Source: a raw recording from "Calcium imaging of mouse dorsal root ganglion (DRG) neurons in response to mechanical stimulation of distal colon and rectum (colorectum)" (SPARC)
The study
The authors keep colorectum, spinal nerves and DRGs connected ex vivo, stimulate the colorectum mechanically and then with chemicals, and image sensory neurons to characterize the chemosensitivity of colorectal afferents and locate them across thoracolumbar and lumbosacral ganglia.

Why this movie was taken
It is one of many recordings, from the mechanical part of the protocol. T12 ganglion, mouse 20200907, saline group; the file name indicates graded colorectal distension (steps from 15 to 60 mmHg). VGLUT2 sensory neurons express GCaMP6f (brighter when calcium rises); widefield. Only a small share of a ganglion's neurons serve the colon. Left: fluorescence as deposited, reduced in size. Right: same field, aligned, each spot's rise over baseline relative to its surroundings (black none, white 5%), lightly smoothed; it hides field-wide changes, and movement, focus shifts or debris can light it up. Rings or crescents during shifts are probably dust. 175 frames, one in 7 of 1225 kept, so brief events can be missed. No time stamps (complete recordings of this series last about 30 to 35 s); scale and stimulus times not recorded. Not chosen for its content; may be uneventful.

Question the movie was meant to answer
Do any neurons in this ganglion change calcium during colorectal distension, and if so which, when and how?

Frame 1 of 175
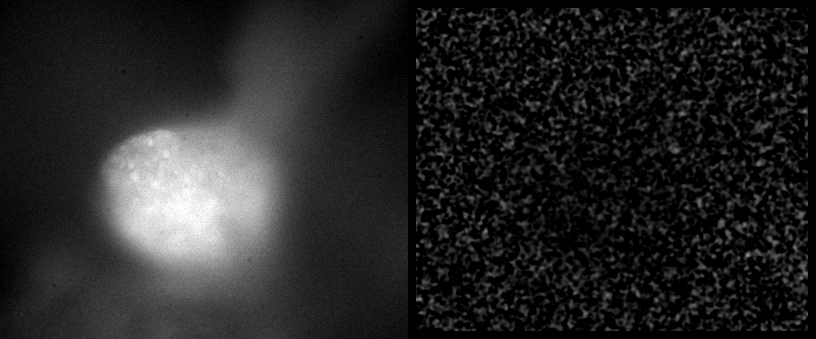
The T12 ganglion is a packed cluster of sensory cell bodies, each with one axon that splits into a branch to peripheral tissue and a branch toward the spinal cord. A dim trunk, probably spinal nerve or root, joins the ganglion and is out of focus. At thoracolumbar levels, colonic afferents are known to travel mainly through the splanchnic nerves. When the gut wall stretches, mechanosensitive channels in their endings depolarize them, and spikes run to the ganglion, where they can invade the soma and open voltage-gated calcium channels. GCaMP6f in the VGLUT2 neurons then brightens, so each soma reports its own afferent's firing. Graded distension would ask which few somata serve the colon, and whether they fire at low or only at high pressure.

For now the ganglion gives no sign of a response. Its glow is steady GCaMP and tissue fluorescence, with small bright somata resolved along one margin and the rest blurred by neurons at other depths. Those bright somata may simply express more indicator or hold higher resting calcium; a single frame cannot show firing. The relative-rise map holds only fine-grained noise, no stronger over the ganglion than outside it, and no soma-sized spot stands out.

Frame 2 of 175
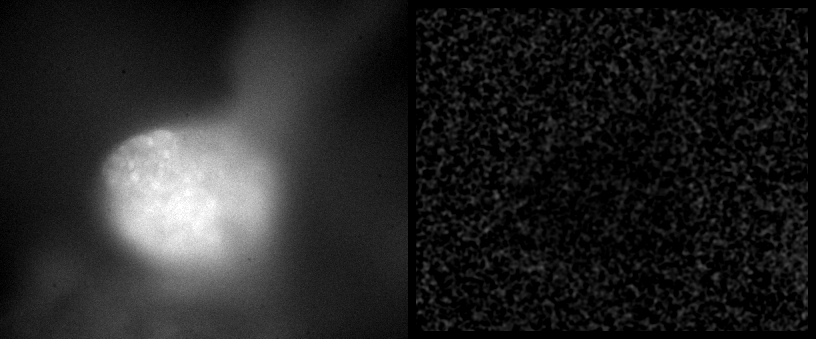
The ganglion's neurons stay at rest over this interval, roughly a fifth of a second if this recording has the usual length for its series. The bright somata along the margin keep the same positions and brightness, and no cell body rises above its surroundings in the relative-rise map. The faint speckle there is somewhat weaker than before, inside and outside the ganglion alike, so it reflects camera noise rather than calcium.

This quiet says little yet about colonic input. The distension may not have begun, the few colonic afferents here may be silent at low pressure, or their somata may lie too deep and blurred to detect. GCaMP6f rises within tens of milliseconds of a spike and fades over hundreds in other neurons, so a sustained burst should span several of the kept frames, whereas a single spike could be too small or too brief to show.

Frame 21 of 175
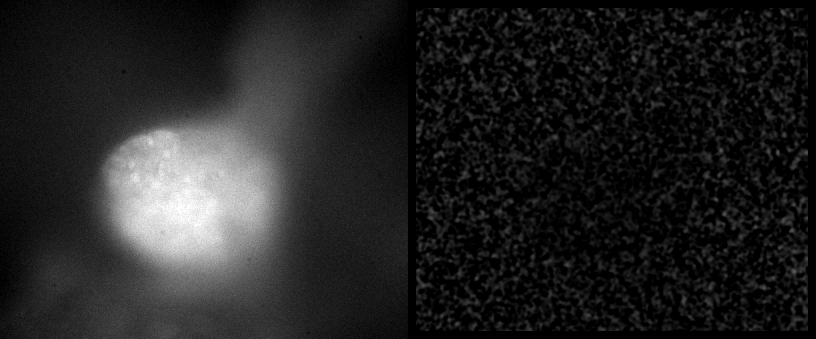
The T12 neurons remain quiet for roughly another three and a half seconds, judging from the usual length of these recordings. The resolved marginal somata keep their brightness and position, and no soma-sized rise builds or persists across the interval. The relative-rise map flickers at random and is, if anything, calmer over the ganglion, as expected where brighter tissue gives proportionally less noise.

This stretch is long enough that sustained firing in a well-focused soma should have shown. The bright marginal cells are therefore more likely rich in indicator or high in resting calcium than caught mid-burst. Most sensory neurons are known to be silent without a stimulus, because their spikes normally start at peripheral endings, so the quiet fits a colon not yet distended, or stretched below threshold for any afferents here. Haze from neurons at other depths would also dilute a weak response, so silence of the deeper cells is less certain.

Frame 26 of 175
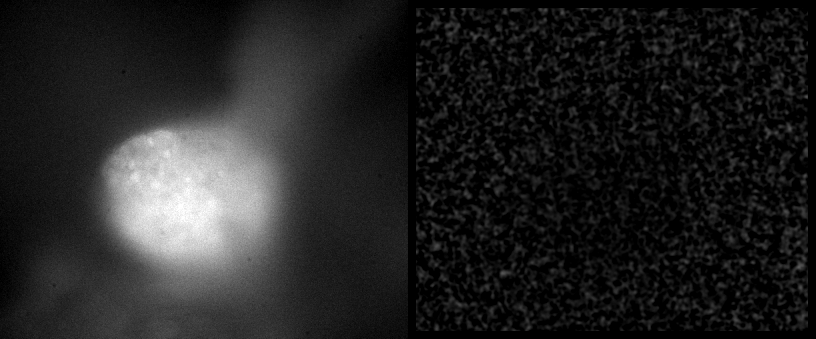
The T12 neurons stay at rest for about another second, if the recording has the usual length. No resolved marginal soma brightens, and the relative-rise map shows no soma-sized spot that returns in the same place from one kept frame to the next. The largest fluctuations lie outside the cell bodies, including over the out-of-focus trunk and the empty field beside it, and are no bigger than ordinary frame-to-frame flicker.

That placement argues against afferent activity. A spike train arriving from the colon should show best in a soma, where calcium entering through voltage-gated channels can build up over many spikes. Calcium signals in the thin axons of the trunk would be hard to see at this focus, so the dark trunk does not rule out passing spikes. The quiet still fits either an undistended colon or a pressure below threshold for the afferents in view.

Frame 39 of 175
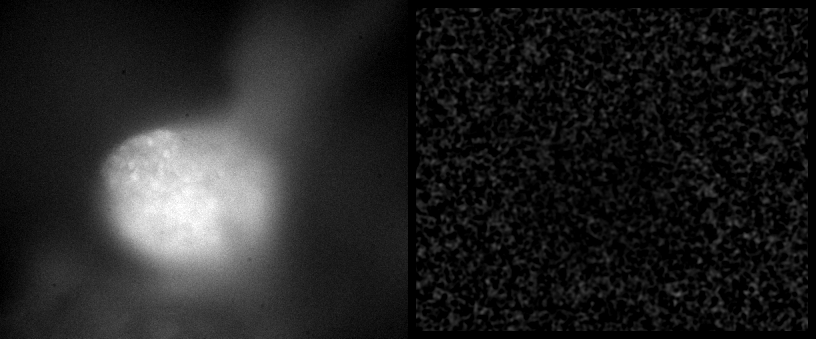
The T12 neurons stay quiet for another two to three seconds, if the recording has the usual length, which makes roughly seven to eight seconds without a visible calcium rise. The resolved marginal somata hold their brightness. The relative-rise map shows only speckle that rearranges from one kept frame to the next, strongest in the dim surroundings rather than over cell bodies.

If the distension steps are packed into about 30 seconds, the lowest pressure could already have been applied, though nothing here shows it. In other work, many colonic stretch-sensitive afferents have low thresholds and keep firing, with some adaptation, while the wall is held stretched. Such a neuron in focus should probably have accumulated enough somatic calcium to stand out for several kept frames. The silence therefore means either that the colon is still slack or that no low-threshold colonic soma lies among the resolved cells; high-threshold afferents remain untested.

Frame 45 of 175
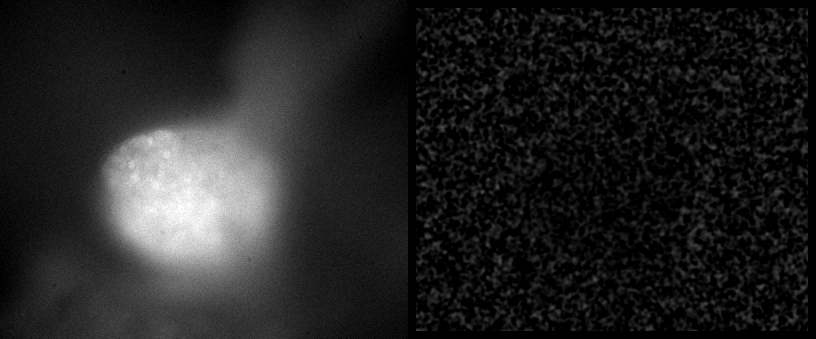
The T12 neurons stay at rest for about one more second, bringing the quiet to roughly eight or nine seconds if the recording has the usual length. The resolved marginal somata keep their brightness, and no soma-sized rise persists from one kept frame to the next. The largest flicker again falls mainly beyond the ganglion's densest part, where dim signal makes noise proportionally larger.

The ganglion also holds its position and focus. Inflating the colon could tug on the attached nerves, so this stillness gives no hint that a distension step has begun. It is weak evidence, since the ganglion is probably held in place and the long nerve path could absorb such movement. The quiet therefore adds only a little to the case against ongoing low-threshold firing in the resolved cells, and still leaves open afferents recruited at higher pressure or hidden in deeper layers.

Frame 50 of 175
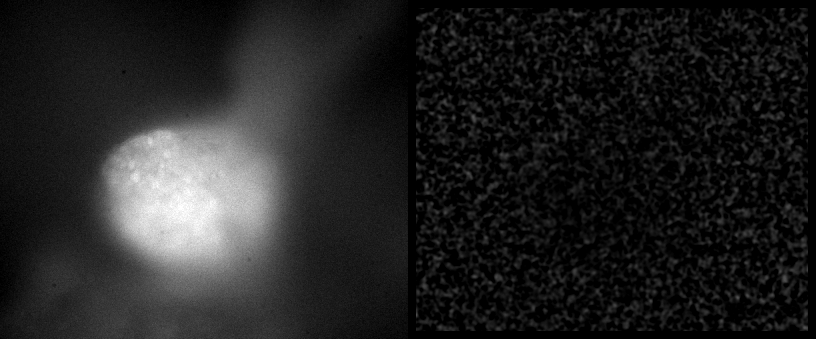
The T12 neurons remain at rest for about another second, which makes the quiet roughly nine to ten seconds if the recording has the usual length. The resolved marginal somata neither brighten nor fade beyond frame-to-frame flicker. The relative-rise map keeps only shifting speckle, most of it in the dim surroundings, and no soma-sized spot recurs.

The quiet also bears on the state of the preparation. Damaged sensory neurons are known to fire spontaneously, and dissection could provoke this, yet no resolved soma shows such repeated calcium transients. That leaves a steady background against which a later stretch response would be easy to recognize, although isolated spikes could still go unseen. It does not show that these cells are healthy or able to respond, since silent neurons could also be unresponsive or simply serve tissues other than the colon.

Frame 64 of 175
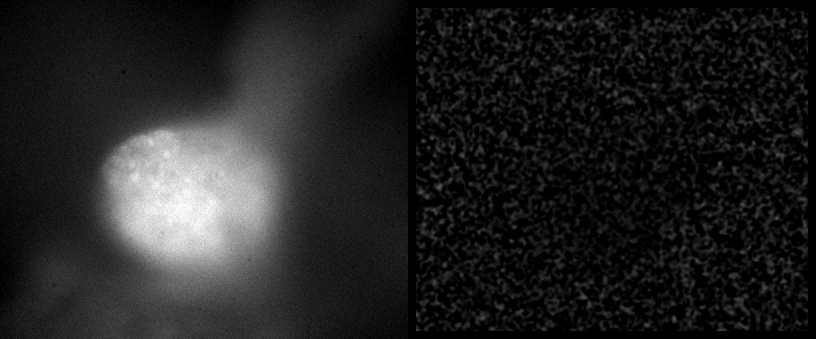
The T12 neurons stay at rest for another two to three seconds, which brings the quiet to roughly twelve seconds if the recording has the usual length. No resolved marginal soma brightens, and the relative-rise map shows no soma-sized spot that holds its place from one kept frame to the next. The raw fluorescence shows no broad calcium rise that the map would hide. Since the start it has instead slipped by about 2% over the whole ganglion, and the surroundings have dimmed too, with the fade slowing as it goes. That suggests bleaching rather than calcium leaving the cells.

Anatomy alone could explain much of this silence. In mouse tracing, distal colon neurons are by far most numerous in L6, with far fewer in T13 to L1 and only a few scattered at T10 to T12; T12 serves mainly the proximal colon (PMC11263295). Stretch of the colorectum may therefore reach very few of the neurons here. Most of the resolved somata probably serve skin, muscle or other viscera, and would stay silent even during a distension step. Continued quiet therefore says more about how sparse colonic input may be among these cells than about whether stretch has begun.

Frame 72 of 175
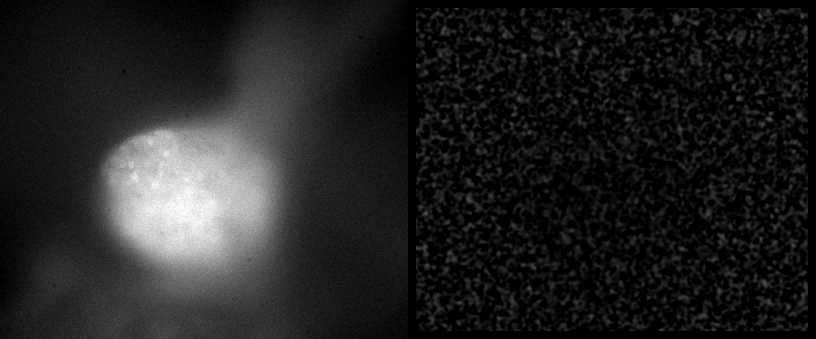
The T12 neurons stay at rest for about another one and a half seconds, bringing the quiet to roughly thirteen seconds if the recording has the usual length. The resolved marginal somata hold their brightness, and the relative-rise map shows no soma-sized spot over the ganglion. One faint speck lies out in the empty field, away from any cell body, and has faded again by the latest kept frame, so it is not a neuronal response.

The type of afferent that reaches this level may also matter. In other work on mouse colon, the splanchnic pathway is dominated by mesenteric and serosal afferents, which answer probing of the gut wall or mesentery and are driven by stretch only at high threshold (PMC6288476). Any colonic neurons in view could therefore stay silent at low or moderate distension and join in only at the strongest steps. Without the pressure record, this cannot be separated from a colon that is still slack.

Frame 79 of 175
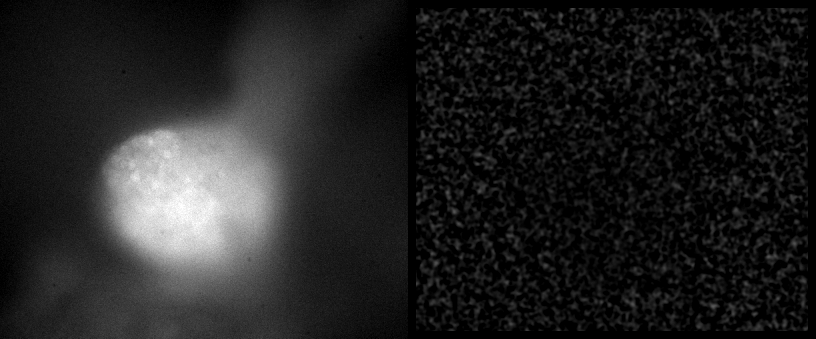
The T12 neurons stay at rest for a little over another second, bringing the quiet to roughly fourteen or fifteen seconds, nearly half of the recording if it has the usual length. The resolved marginal somata keep their brightness, and the relative-rise map shows only speckle that rearranges between kept frames, weakest over the ganglion itself. The faint speck noted earlier in the empty field has not persisted, which fits noise.

A silent soma is not quite proof of a silent axon. In sensory neurons the soma sits on a side branch, and in other work spikes can travel on toward the spinal cord while some fail to invade the cell body, especially at high firing rates in unmyelinated fibres. Such failures would probably shrink a somatic calcium signal rather than abolish it during sustained firing, so inactivity or lack of colonic input remains the simpler reading for the cells in focus.

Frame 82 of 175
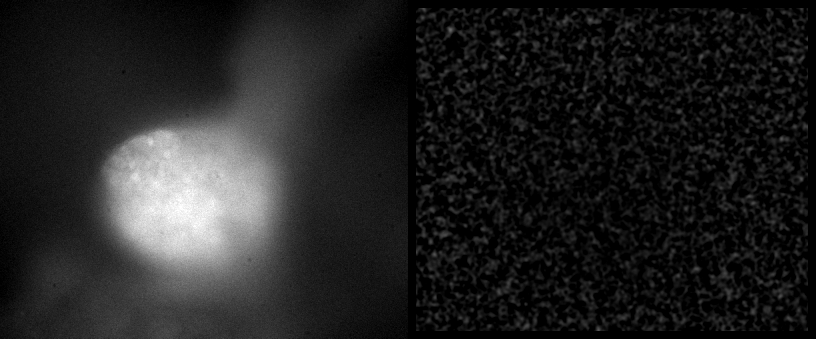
The T12 neurons stay at rest for about another half second, if the recording has the usual length. The resolved marginal somata keep their brightness, and the relative-rise map shows only speckle with no soma-sized spot, weaker over the ganglion than in the dim surroundings.

The interval is short, but GCaMP6f responds fast enough that a vigorous burst starting within it should already have begun to lift a well-focused soma. So no strong onset is visible among these cells. A rapidly adapting afferent, which fires a few spikes as the gut wall starts to stretch and then stops, could still leave too small a calcium rise to see, especially in a large or blurred soma. The earlier reading stands: these cells are either not being driven by the colon or not served by it.

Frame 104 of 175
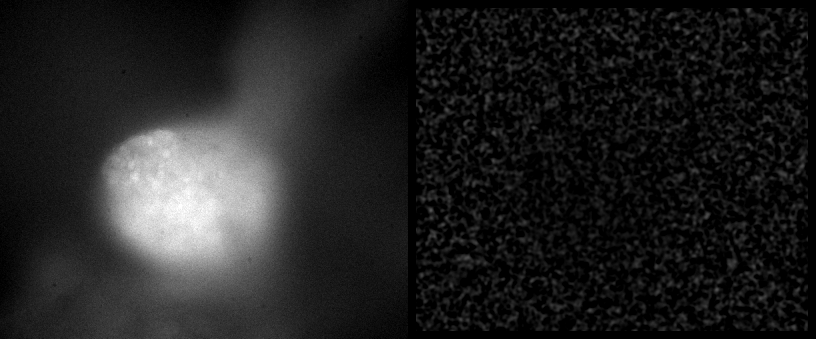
The T12 neurons stay at rest for about another four seconds, bringing the quiet to roughly eighteen to twenty seconds, well past the midpoint if the recording has the usual length. The resolved marginal somata show no lasting brightening, and the relative-rise map holds only shifting speckle, strongest in the dim surroundings. The ganglion also keeps its position.

If the pressure steps began early, some of the higher ones may have passed by now, which would make high-threshold stretch afferents among the focused cells less likely; without the pressure record this remains a guess. Silence to stretch would not by itself exclude a colonic connection. In other work, a sizeable minority of mouse colonic afferents are mechanically insensitive until inflammatory mediators sensitize them. Such neurons could be present here and show themselves only to chemical stimuli, which the study applies separately.

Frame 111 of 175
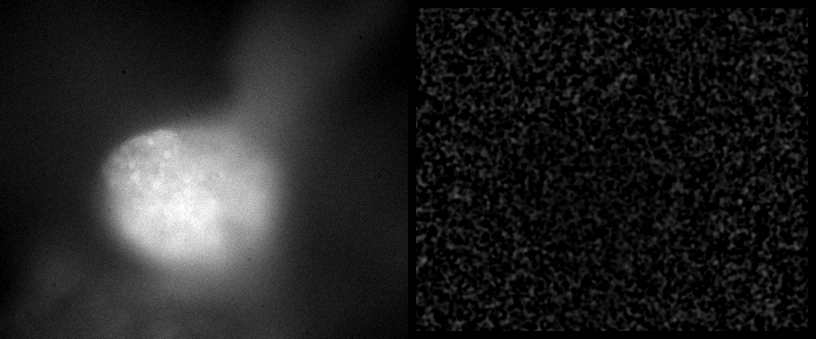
The T12 neurons stay at rest for a little over another second, which brings the quiet to roughly 19 to 22 seconds if the recording has the usual length. The resolved marginal somata neither brighten nor fade on their own. The relative-rise map holds only speckle that rearranges between kept frames, and its strongest flicker lies away from the cell bodies.

The gut wall's own muscle could in principle drive afferents too, since tension-sensitive endings can fire during contractions as well as during imposed stretch. That drive is probably weak here. In a closely related colorectum and ganglion preparation, the bath contains nifedipine, which blocks the L-type calcium channels smooth muscle needs to contract (PMC6513768). If the same bath was used, the lack of intermittent activity is expected, and imposed distension is the main mechanical input left. The simplest reading remains that few or none of the focused neurons receive effective mechanical input from the colon at this moment.

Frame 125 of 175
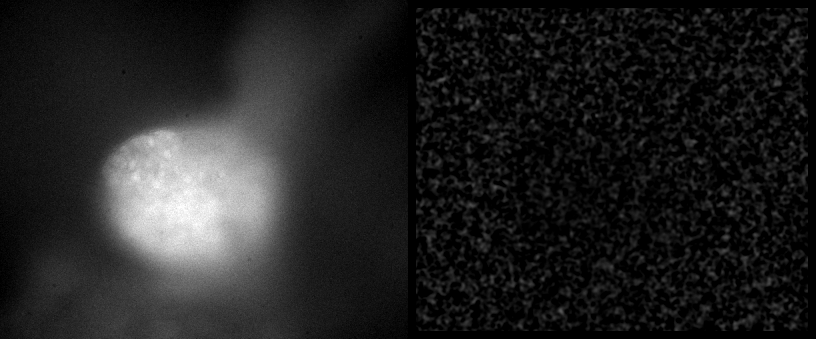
The T12 neurons stay at rest for another two to three seconds, bringing the quiet to roughly 21 to 25 seconds if the recording has the usual length. The resolved marginal somata hold their brightness, and the relative-rise map shows only speckle that rearranges between kept frames, with no soma-sized spot over the ganglion.

Missing indicator is probably not the main reason. In other work, VGLUT2 is expressed by most DRG neurons, including most nociceptors, so colonic neurons here would be expected to carry GCaMP6f, although expression can vary between cells and many lie out of focus. DRG somata also receive essentially no synaptic input and are wrapped individually by satellite glia, so activity in a few colonic cells would not normally recruit their neighbours. The silence of the focused cells therefore says little about the blurred ones, each of which reports mainly its own peripheral ending.

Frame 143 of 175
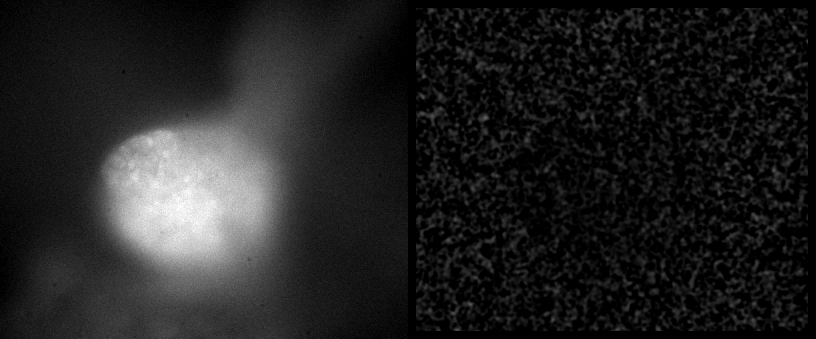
The T12 neurons still show no calcium response over another three seconds or so, which brings the quiet to roughly 24 to 29 seconds if the recording has the usual length. No soma-sized rise holds its place over the ganglion, and the few stronger specks at the end lie away from the resolved somata and fit noise.

The ganglion is also mechanically still. The marginal somata stay as sharply separated as before, and any displacement is a small fraction of a soma's width. If the colon was stretched during this interval, the pull did not reach the ganglion along the nerves, or was absorbed on the way. That stillness cannot date a pressure step, but it removes one source of doubt: a soma that brightened now would be reporting calcium rather than sliding into focus. None does, so any stretch in this interval left the focused cells undriven or only weakly driven.

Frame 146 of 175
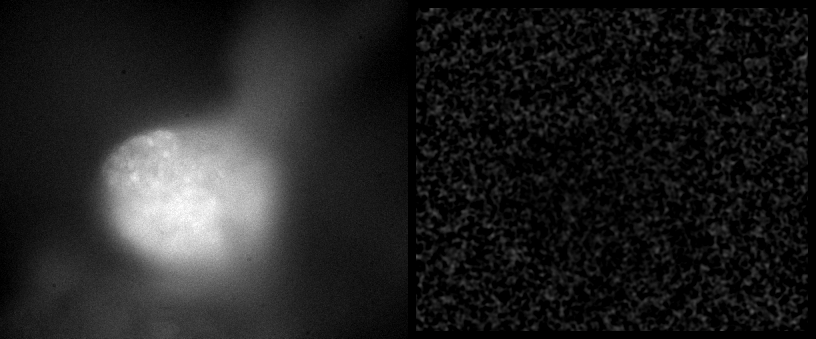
The T12 neurons stay at rest for about another half second, which brings the quiet to roughly 25 to 29 seconds if the recording has the usual length. The marginal somata are crisply separated, in the same places and with the same relative brightness as before, and the relative-rise map holds only rearranging speckle, weakest over the ganglion.

No soma carries a calcium rise across these frames either. GCaMP6f would still be fading after a vigorous burst half a second earlier, so strong firing in a focused cell just before or during this interval is unlikely. Blurred, deeper neurons remain untested.

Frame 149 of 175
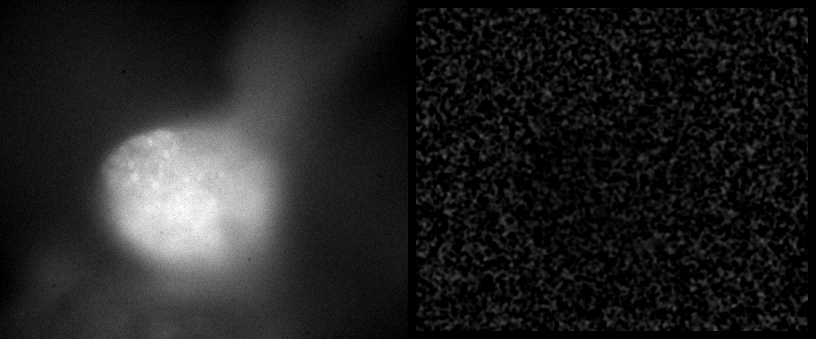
The T12 neurons stay at rest for about another half second, bringing the quiet to roughly 25 to 30 seconds if the recording has the usual length. The resolved marginal somata keep their positions and relative brightness. The relative-rise map holds only rearranging speckle, weakest over the ganglion, and no soma-sized spot carries over between kept frames.

Slow conduction is unlikely to be hiding a response. Most colonic afferents are known to be unmyelinated or thinly myelinated, and even at around half a metre per second, spikes would probably cross the few centimetres from gut to ganglion in about a tenth of a second. Stretch-evoked firing should therefore reach a focused soma within a kept frame or so. The silence more probably reflects endings that are not being driven, or cells that serve other tissues, than signals still on their way.

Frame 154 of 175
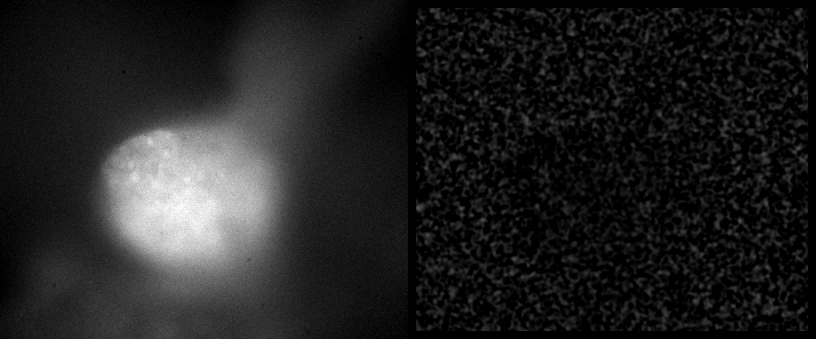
The T12 neurons stay at rest for about another second, bringing the quiet to roughly 26 to 31 seconds if the recording has the usual length. The resolved marginal somata keep their relative brightness, and the relative-rise map holds only rearranging speckle, weakest over the ganglion, with no soma-sized spot.

The lack of any fall in a single cell is also informative. A neuron already firing when the recording began could have its raised calcium counted as baseline, and the map shows only rises. If its drive then weakened, as afferents adapted or pressure was released, its soma should dim more than its neighbours as calcium was pumped out or taken up into internal stores. The bright marginal somata have dimmed by a few percent since the start, but together with the rest of the ganglion, as bleaching would produce. That favours a stable difference in indicator level or resting calcium between cells over ongoing firing, although perfectly steady firing or slight extra dimming would escape notice.

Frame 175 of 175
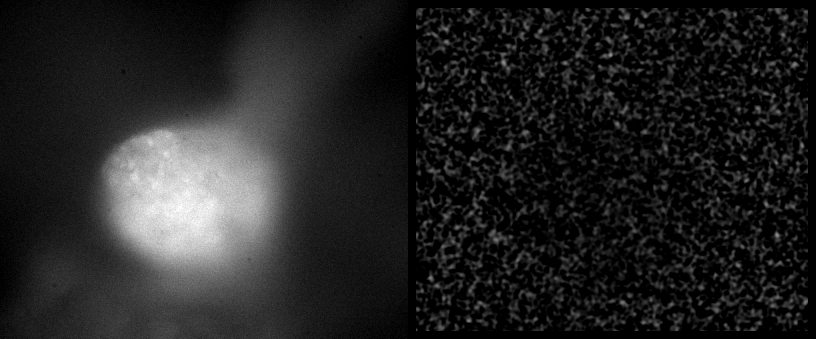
The T12 neurons end the recording as they began, with no visible calcium response over the last three to four seconds if it has the usual length. The marginal somata keep their brightness relative to the rest of the ganglion. Late on, a faint band lies along the ganglion's edge near them, with a darker patch just inside. The band rises by only about 1% and has gone by the final frame. Its place just outside the cell bodies suits a very slight shift or tilt of the ganglion better than firing. The stronger speckle in the last frame covers the whole field, as in the first frame, so it is noise.

For the focused cells, the answer is that no neuron visibly responded. A rise of about 3% held for two seconds should have shown in them; a single spike could have been lost. Probably few or none of them supply stretch-sensitive endings in the colon, since distal colon afferents are sparse at this level and many splanchnic ones answer only strong stretch. Without a pressure record, effective distension is unconfirmed, and brief firing, blurred deeper neurons and mechanically insensitive, chemosensitive afferents remain untested.

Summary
The T12 ganglion packs together sensory somata whose axons link peripheral tissue to the spinal cord. Stretch of the colon should depolarize mechanosensitive endings and send spikes to the ganglion. Where spikes invade a soma, calcium enters through voltage-gated channels and GCaMP6f brightens, so each VGLUT2 neuron reports its own activity.

The resolved neurons, small bright somata along one margin, stayed at rest from frame 1 to frame 175, roughly 30 to 35 s if the recording has the usual length for its series. Their positions, sharpness and relative brightness held, and the relative-rise map showed only shifting noise, generally weakest over the ganglion. The whole ganglion faded by about 4%, fastest at first, as bleaching would produce. Near the end, in roughly the last two seconds, a band about 1% brighter stood out along the ganglion's edge, with a slightly darker patch inside it, and was gone by the last frames; a very slight shift or tilt explains this better than firing. No soma gained or lost calcium on its own.

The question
No neuron visibly changed calcium, so there is no responder to locate or time. The movie answers the question partly. For the focused marginal somata, strong sustained firing is unlikely: a rise of about 3% lasting two seconds should have stood out, and none did. For the ganglion as a whole it gives no clear answer. Deeper neurons are blurred together, one frame in seven was kept, and a few spikes could pass unseen. The silence does not mean that this ganglion cannot respond. In a companion distension recording of the same ganglion, focused at another depth, one soma at this margin climbs by about 12% over roughly the last sixth of the recording, and a second gives brief rises of about 3%. Neither spot changes here by more than about half a percent. Without a pressure record, I cannot tell which steps the colon received, so this silence cannot be assigned to low or high pressure, or taken as proof that T12 lacks stretch-sensitive colonic afferents.

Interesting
1. The companion recording's responder is silent here. Its firing may have been unrelated to distension, its afferent may have adapted or the colon may have been stretched less this time, or its soma may lie too far from this focus. The difference is clear, the cause a guess. Repeated distensions at both depths with logged pressure would separate these.

2. Neighbouring somata differ steadily in brightness. This probably reflects indicator level, cell type or depth, though resting calcium could contribute. The stability is clear, the cause a guess. A calcium-independent reference fluorophore or a calcium calibration, then staining for subtype markers, could separate these.

3. The resolved somata show no visible spontaneous transients. Their axons may have survived dissection without becoming hyperexcitable, or these particular cells may be unable to respond. I am fairly sure of the quiet, though single spikes could be missed, and unsure of the cause. Electrical stimulation of the spinal or splanchnic nerve, followed by high potassium, would show whether they conduct and whether their indicator works.

